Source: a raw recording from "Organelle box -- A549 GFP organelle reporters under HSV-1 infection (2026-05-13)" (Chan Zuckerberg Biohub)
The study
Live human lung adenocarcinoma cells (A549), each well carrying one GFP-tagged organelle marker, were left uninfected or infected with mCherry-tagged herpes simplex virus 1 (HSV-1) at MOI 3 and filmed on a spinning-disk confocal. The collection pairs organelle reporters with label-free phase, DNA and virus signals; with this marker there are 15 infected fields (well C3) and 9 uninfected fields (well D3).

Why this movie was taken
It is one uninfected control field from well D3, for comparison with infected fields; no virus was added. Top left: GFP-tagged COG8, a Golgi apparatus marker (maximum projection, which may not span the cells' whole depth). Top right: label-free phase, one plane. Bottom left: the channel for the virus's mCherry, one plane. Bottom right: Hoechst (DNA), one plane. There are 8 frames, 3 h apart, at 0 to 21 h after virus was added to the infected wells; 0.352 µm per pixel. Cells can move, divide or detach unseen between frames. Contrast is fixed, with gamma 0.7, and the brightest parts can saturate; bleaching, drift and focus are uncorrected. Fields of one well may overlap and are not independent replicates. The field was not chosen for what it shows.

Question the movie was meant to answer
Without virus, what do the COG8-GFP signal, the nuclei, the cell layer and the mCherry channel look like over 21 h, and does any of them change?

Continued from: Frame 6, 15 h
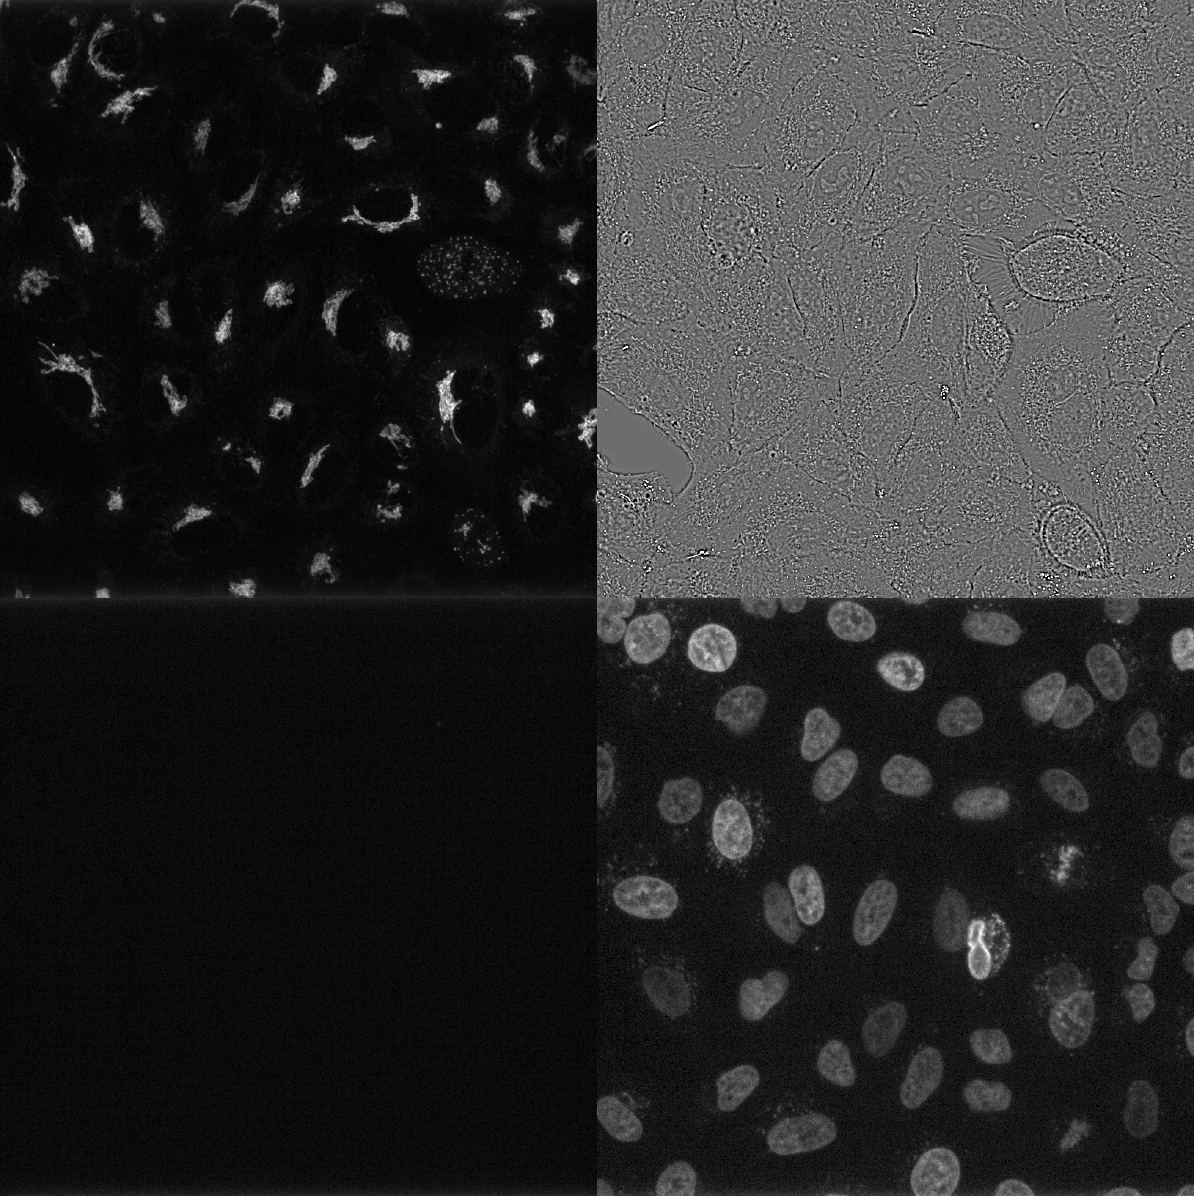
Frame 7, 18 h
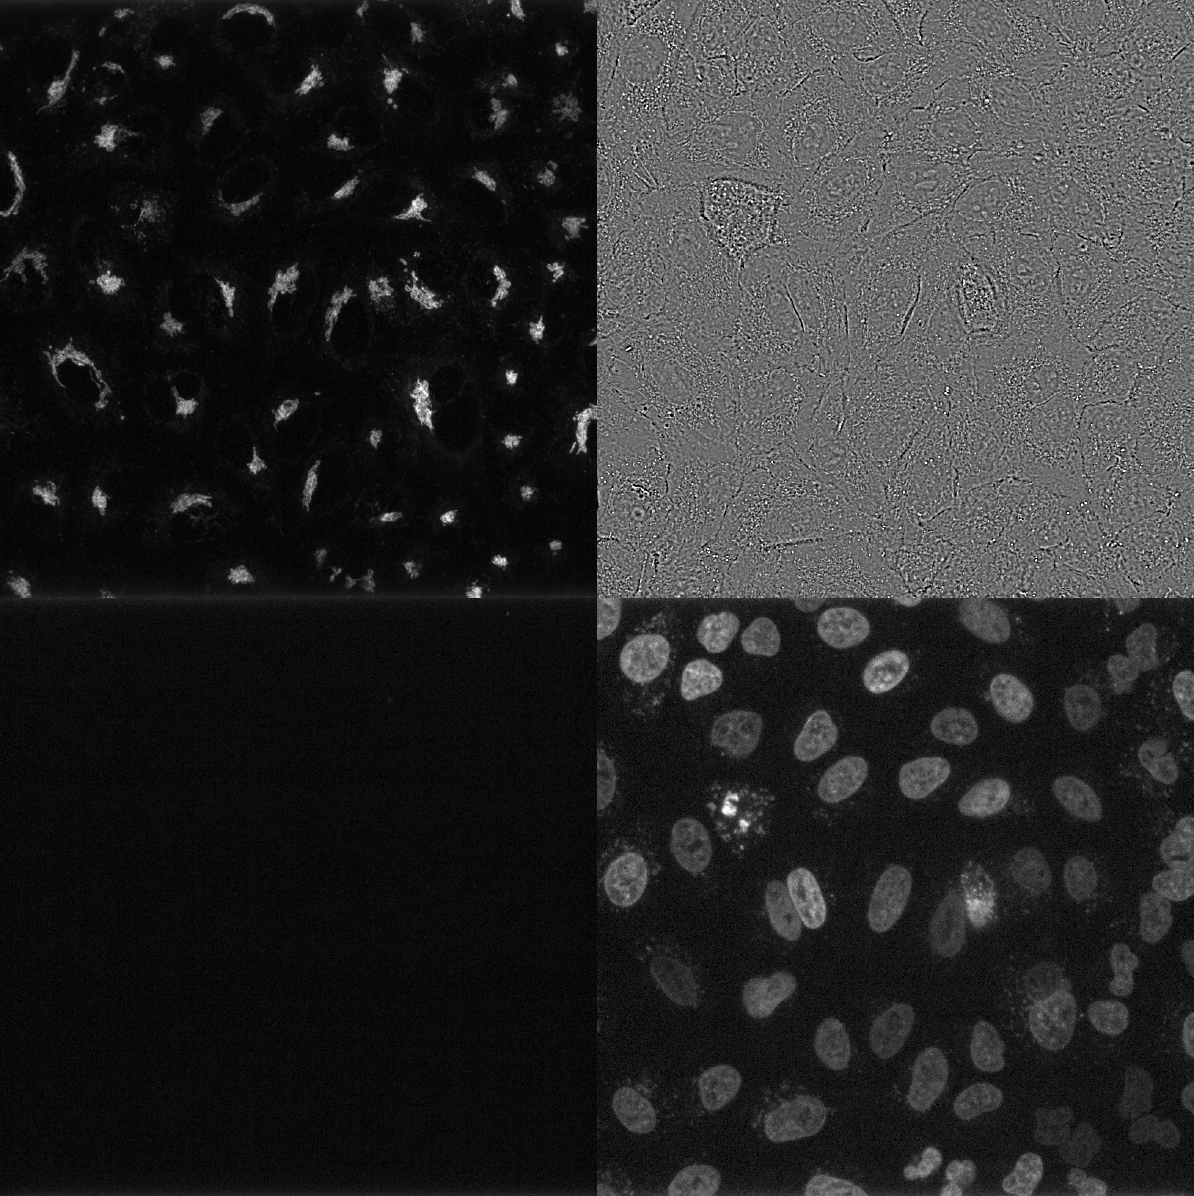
Both mitoses seen at 15 h have probably finished. Two dim interphase nuclei, each with a gathered COG8 cluster, now occupy the larger cell's place, and the smaller cell appears replaced by two irregular nuclei near small clusters. Golgi dispersal was therefore reversible here within 3 h. The suspected prophase cell at upper left has also probably divided: two bright nuclei with small COG8 pieces stand at its place. At the bottom edge, a single nucleus appears replaced by two small, indented ones among loose COG8 fragments. Respreading has closed the bare patch beside the former mitotic cell, and the lower-left gap is filled.

At upper left, a cell with cytoplasmic Hoechst puncta has contracted into an angular, granular body. Its chromatin has condensed into unequal bright clumps, and its compact COG8 cluster has become a dim haze of dots. Together these fit a mitosis, perhaps with misaligned chromosomes; one frame cannot exclude apoptosis. The Golgi dispersal carries no mCherry signal.

The stressed cell has contracted to a small, sharply outlined body. Its bright nuclear rims have given way to diffuse, speckled Hoechst, suggesting a shift out of plane or nuclear breakdown, yet it keeps a COG8 patch. The mCherry channel stays dark apart from faint specks.

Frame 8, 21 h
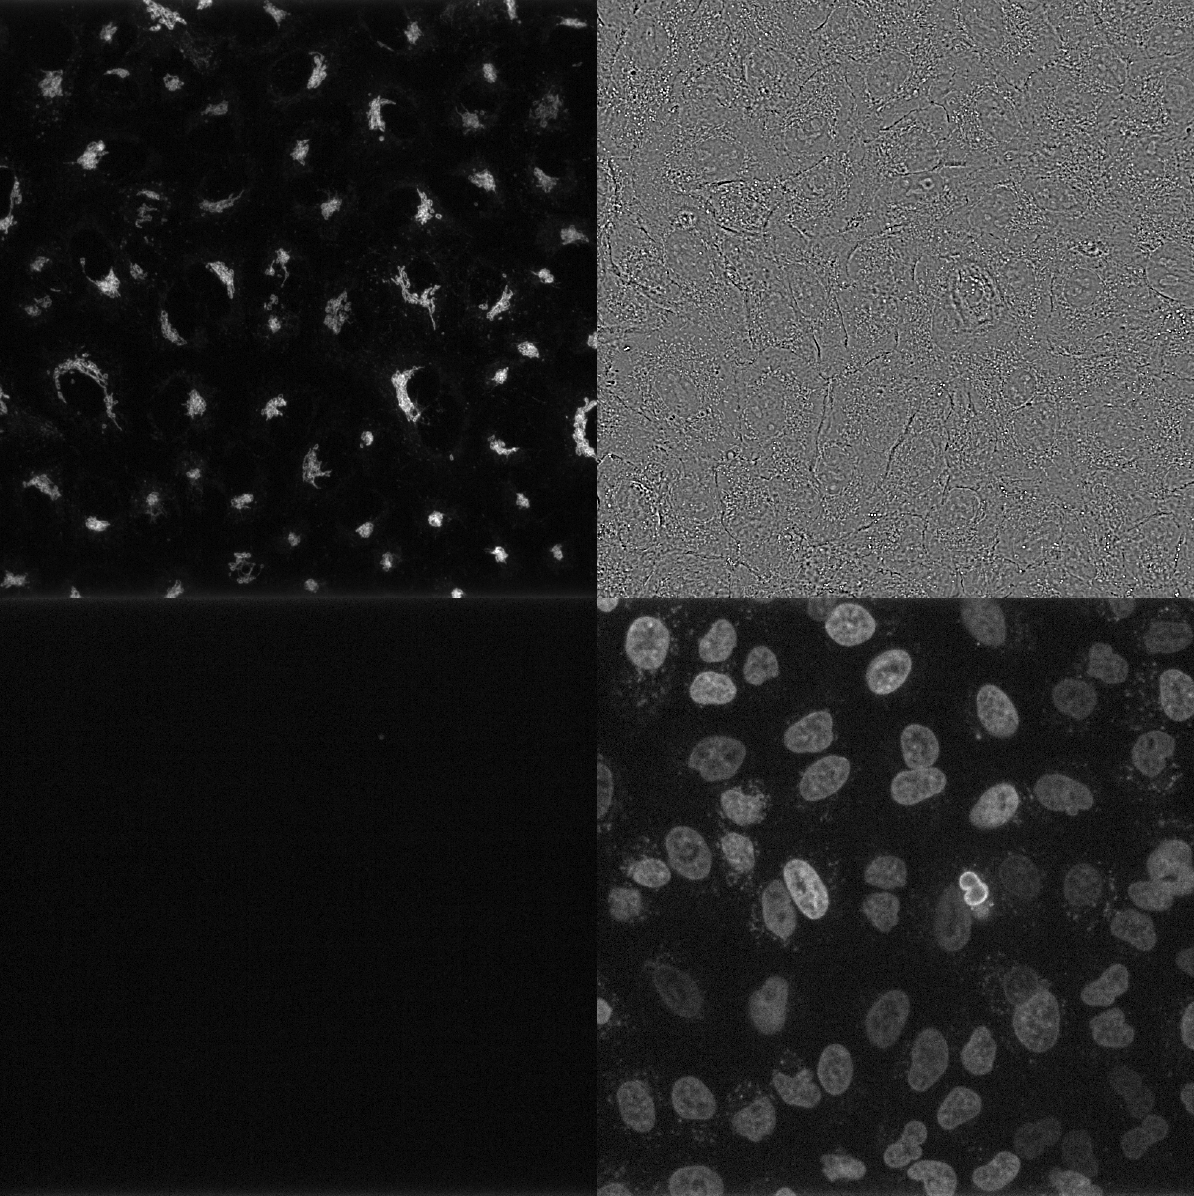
The angular, granular cell at upper left has most likely completed mitosis: two interphase nuclei now occupy its place, both ringed by Hoechst puncta like the parent's. One daughter shows a loose COG8 network, the other a small cluster, so its Golgi is regathering and the condensed clumps at 18 h were not an irreversible collapse.

Three more single nuclei, at left, near the centre and at lower left, appear replaced by pairs beside small or broken COG8 signals, so the now-confluent sheet still proliferates. Cytoplasmic Hoechst puncta surround more of its nuclei.

The stressed cell's two compact, bright-rimmed nuclear lobes are back in view, so the diffuse 18 h signal was probably a focal shift rather than nuclear breakdown. Together they cover roughly half the nuclear area seen at 9 h. Its compact COG8 patch is gone: only faint scattered dots remain over the cell, and the bright branched Golgi beside it belongs to a neighbour. Persistent chromatin compaction, a contracted body and now Golgi loss make slow death more likely, though the cell is still in place.

The mCherry channel shows one speck matching COG8-channel and Hoechst spots, again favouring autofluorescence. Without virus, Golgi dispersal here mainly tracks division, with this injured cell as the exception.

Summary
The COG complex tethers recycling vesicles that return enzymes between Golgi cisternae, and COG8-GFP shows how each cell arranges those stacks. In these uninfected A549 cells, interphase Golgi ranged from compact clusters to crescents, branched ribbons and open rings. Several cells held a ring, crescent or long ribbon before dividing and their daughters had small clusters, as in another human line whose Golgi is compact in G1 and encircles the nucleus in G2 (PMC7290758). Probable post-mitotic sisters at 0 h held COG8 fragments, which had gathered into single clusters by 3 h. A prometaphase cell at 6 h kept a central patch with scattered pieces, and two nuclei with gathered COG8 flanked its place at 9 h. At 15 h two mitotic cells had dispersed their Golgi, and probable daughters had gathered COG8 at 18 h. Mitotic kinases, known from other cells to unlink the ribbon (PMC4726779), probably drove the dispersal. Nuclei rose from about 30 to about 70, counting those cut by the edge. Division contributed, probably with cells moving in, while spreading closed the central gaps by 9 h and the last gap by 18 h. One cell with compact, bright-rimmed chromatin contracted and had lost its COG8 patch by 21 h; it is probably dying.

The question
Largely answered for this field. The mCherry channel stays nearly dark and flat from 0 to 21 h, whereas in two infected fields it fills many cells and rises from 6 h onward. Its clearest speck is one autofluorescent granule visible at most time points. The cell layer goes from about one-fifth bare to confluent (0, 18 h), and nuclei become more numerous, often small and paired, without a general collapse. COG8 signal persists, but its mean brightness within the Golgi falls by about a quarter, and other uninfected fields of this well show a similar fall. Total signal in the field hardly changes while nuclei more than double, so each cell holds less; division and bleaching cannot be separated here. Its arrangement changes with the cell cycle: marked dispersal in mitosis (6, 15 h), gathering afterward (9, 18 h) and many small clusters by 21 h. Infected fields should therefore be compared at matched time, density and cell-cycle stage. Three-hour gaps leave lineages inferred, and single-plane nuclei, uncorrected intensity and one field limit broader conclusions.

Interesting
First, the granular cell at right with clustered nuclei probably became a binucleate cell. Its two COG8 patches (0 h) came together, and one long ribbon lies beside two touching nuclei from 6 to 21 h, with no visible division. Failed cytokinesis followed by centrosome clustering could unite the Golgi. Confidence is moderate; membrane and centrosome labels with 3D imaging would test it.

Second, mitotic cells differ in Golgi dispersal: many separate dots in the larger 15 h cell, coarser fragments in the smaller one, and a retained patch at 6 h. Stage or Golgi size could explain this. The difference is clear, its cause uncertain; five-minute imaging with cell-cycle and second Golgi markers would help.

Third, cytoplasmic Hoechst puncta surround more nuclei by 21 h, and the bright-rimmed cell had them early. Strong puncta outside nuclei rose from about 1 to 109 here, and less steeply in three other uninfected fields, one of which overlaps this one; the two infected fields examined rose only to 12 and 25, so infection is not needed. A punctate cell still divided (15 to 21 h), so puncta do not mark dying cells. Lysosomal dye uptake, imaging stress or mycoplasma are possible. The increase is clear, though focus and cell number affect its size; LysoTracker, dye-free and low-light controls, and mycoplasma PCR would separate these.

